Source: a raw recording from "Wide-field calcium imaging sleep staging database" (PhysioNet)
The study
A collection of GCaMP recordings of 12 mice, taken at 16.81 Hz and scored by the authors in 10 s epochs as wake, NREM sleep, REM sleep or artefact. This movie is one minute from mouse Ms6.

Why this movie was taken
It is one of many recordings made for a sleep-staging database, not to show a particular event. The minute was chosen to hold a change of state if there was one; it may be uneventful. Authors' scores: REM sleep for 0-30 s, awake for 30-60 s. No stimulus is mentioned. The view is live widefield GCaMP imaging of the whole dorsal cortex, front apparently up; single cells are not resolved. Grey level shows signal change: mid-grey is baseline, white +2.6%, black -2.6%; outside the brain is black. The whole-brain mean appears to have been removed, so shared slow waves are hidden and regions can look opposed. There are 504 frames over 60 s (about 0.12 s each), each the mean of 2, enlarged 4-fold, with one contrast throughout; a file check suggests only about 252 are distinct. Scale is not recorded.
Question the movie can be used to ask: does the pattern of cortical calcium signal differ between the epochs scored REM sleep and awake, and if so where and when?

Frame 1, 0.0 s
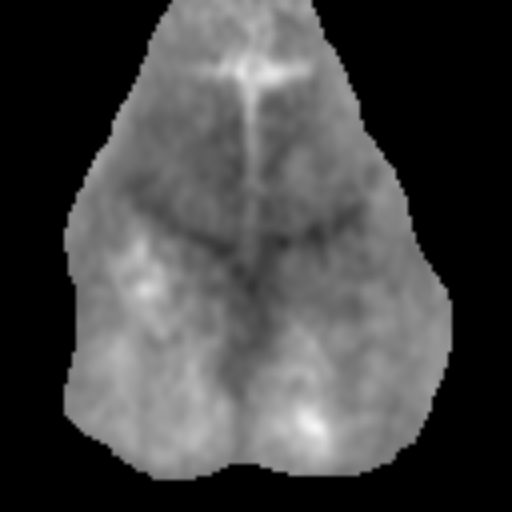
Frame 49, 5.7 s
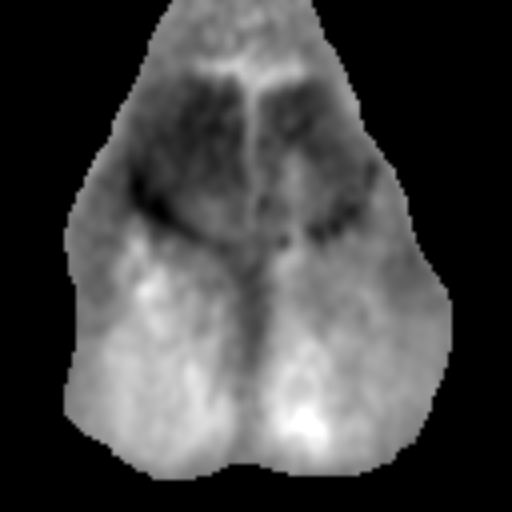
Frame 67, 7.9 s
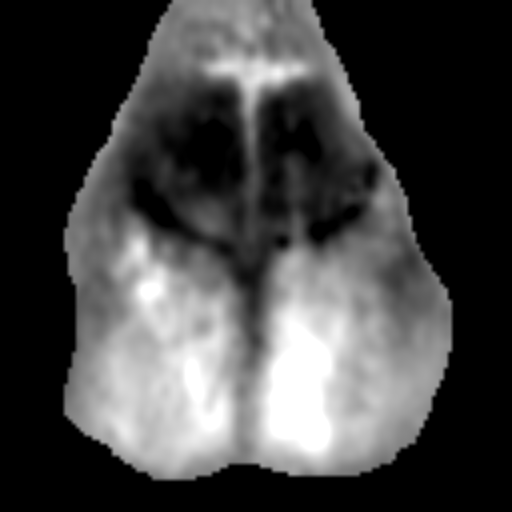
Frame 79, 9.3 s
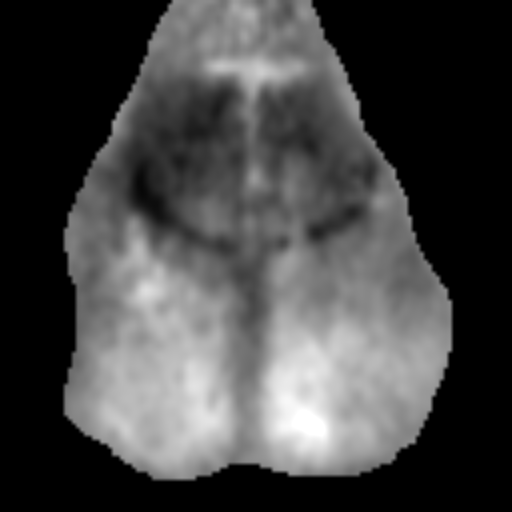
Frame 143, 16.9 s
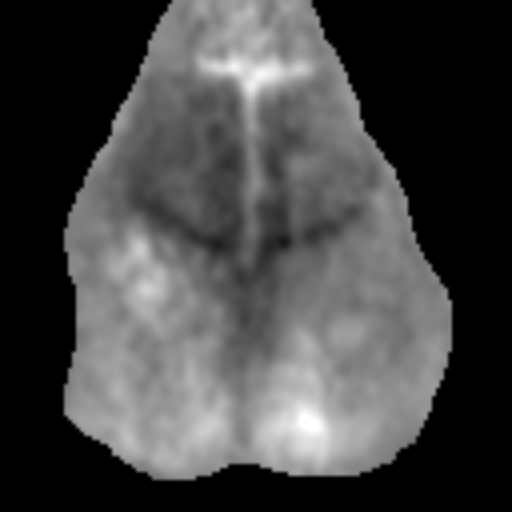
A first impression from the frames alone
Two probably non-neuronal structures reverse sign in opposite directions between REM and late waking, and not in lockstep. Frames: the arcs and the small point beside their junction are dark through most of REM, while the anterior sinus and crossbar are bright. From about 44.9 s parts of the arc and the point are bright, and from 46.2 s the veins are dark. They also separate: at 29.0 s the arc persists on one side while the veins have vanished, and at 39-41 s the crossbar is dark with little visible arc. Inference: subtracting one shared mean through a fixed gain map would make all such structures move together, so at least two optical or vascular components are probably present. The arc geometry suits the coronal suture meeting at bregma, where bone optics rather than neurons would set the contrast.

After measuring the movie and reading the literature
Skull-seam-like arcs and front veins change separately
In one mouse, in two of two minutes that run from dream sleep to waking, two curved lines that look like a skull seam go from dark to bright while a vein-like bar at the front does the reverse on a partly separate time course, most likely a leftover of blood and bone optics rather than nerve-cell activity, although the cause was not tested.

The decisive tests (raw reflectance, movies without mean removal, GFP mice) cannot be run on these files, and the one REM-to-wake movie from a second mouse, Ms7, came out against a general rule: no arcs, and a crossbar of opposite polarity. What follows is about one mouse, Ms6.

In 2 of 2 REM-to-wake movies of Ms6, two thin arcs and a pinpoint go from dark to bright as the mouse wakes. In the main movie the arcs go from about -1.4 to +0.7% and the point from -1.7 to +1.4%. The crossbar does the opposite, +1.4 to -1.3%. The sagittal sinus does not reverse in itself (-0.28 to -0.39%); it looks bright and then dark because the frontal cortex beside it goes from dark to bright. The posterior sinus sides with the arcs, and the one-sided arc at 29 s is really two-sided. The observation is therefore partly confirmed.

The claim that the structures are not in lockstep holds. One arc explains 96-98% of the other but 72-87% of the crossbar, and in the first 28 s only 5% of the ringed sinus. Two components are needed with rings (88% and 11%) and without them (89% and 9%). They part most clearly at 31-32 s and 39-44 s. In fc1 after 46 s, however, arc and sinus run together (R2 0.89). The arcs are also recovered apart from the veins in both NREM/wake movies of Ms6, weakly in fc10.

Could the processing have made it? Mean removal can turn a shared change into opposite signs, so the polarity itself may be a product of it. With one shared signal and a fixed gain it would not break lockstep. Averaging pairs of frames and enlarging do not add slow time courses; clipping is slight, and sideways shift is at most 0.2 px. The baseline is set elsewhere in the recording, so the zero level is arbitrary, and one excerpted minute cannot show how typical the reversal is.

My reading, inferred and not tested, is a slow blood-volume residue shaped by skull and vessel optics, plus a faster venous one. Large REM blood-volume rises that end on waking are known (PMC7758068, PMC13408869). Yet the arc trace also follows frontal-posterior cortical contrast (r 0.94) and fixed patches, so it is not unique to a suture, and neural input is not excluded.

The nearest paper opened, PMC10174627, already separates venous and suture-aligned artefacts in mean-subtracted through-skull calcium movies. What remains is the coronal-like arc reversing against the crossbar after REM, in one of two mice: a modest caution for sleep imaging. The source paper was not found.

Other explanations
1. One shared signal through one fixed gain map. For: 88% is one component. Against: second component persists with no rings and with three ring sizes, and arc-sinus R2 is 0.05 within REM while arc-arc is 0.62-0.82. About 0.05 alone; but mean removal can account for opposite signs, only not for loss of lockstep.
2. Neural border at the arcs (REM frontal-low, posterior-high). For: r 0.94 with frontal-posterior contrast; PMC9653484 reports occipital/retrosplenial REM activation. Against: a thin ridge darker than the frontal cortex, a pinpoint, arcs recovered at the same pixels in NREM/wake movies. About 0.15.
3. Sinus reversal produced by its surround. For: own level -0.28 to -0.39. Supported for the sagittal sinus; excluded for arcs, point and crossbar, which reverse themselves.
4. Movement or focus. Sideways: centres shift at most 0.2 px and single ridge, about 0.03. Focus or brain-skull distance not tested, about 0.05.
5. Blood in suture, dural or calvarial vessels rather than passive bone optics: not separable here, about 0.2.
6. Display scaling or clipping: about 0.01.

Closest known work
Nearest: PMC10174627 (opened). Independent components of mean-subtracted through-skull GCaMP movies; vascular artefacts sit on the rostral rhinal vein, sagittal and transverse sinuses, and other artefacts align with the sagittal and lambda sutures, with artefacts in control mice too. Same: suture-aligned and venous components are distinct. Left as new: arcs placed like the coronal suture, and their reversal against the crossbar at REM-to-wake, in one mouse.
PMC7758068 (opened): arterioles dilate in REM and return within seconds of waking. Same possible driver; no suture or sinus residual in passages read.
PMC13408869 (opened): through-skull fluorescence falls as blood volume rises in REM and recovers on waking; slow and fast vascular bands. No suture effect in passages read.
PMC9653484 (opened): occipital/retrosplenial REM pattern after global signal removal, large vessels masked.
PMC12119086 (opened): uneven hemodynamic occlusion in GFP mice, sagittal sinus suspected; no sleep in passages read.
PMC11116703 (opened): midline and vessel components discarded as contamination.
PMC10152182 (opened): general intact-skull optics; nothing specific found.

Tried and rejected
Sinus as a reversing structure: rejected, only its contrast with the surround reverses. Fixed fast anti-phase between arcs and veins: rejected; first values (-0.5 to -0.7) were contaminated by bridging veins and fell to -0.10 to -0.58 in REM-wake movies and -0.40 to +0.17 in the others. Arc template slid over Ms7 and Ms8: no match. Left-right arc coupling, band-passed: above every shifted template in fc2 and fc1 (0.81, 0.74), above the 95th percentile but not the maximum in fc8 (0.69 against 0.73), not above it in fc10 (0.43), a check. Arcs as the only slow structure: rejected, fixed patches follow the same course. A switch exactly at the scored 30 s: rejected, arcs first cross zero near 34 s in fc2 and 40.5 s in fc1.

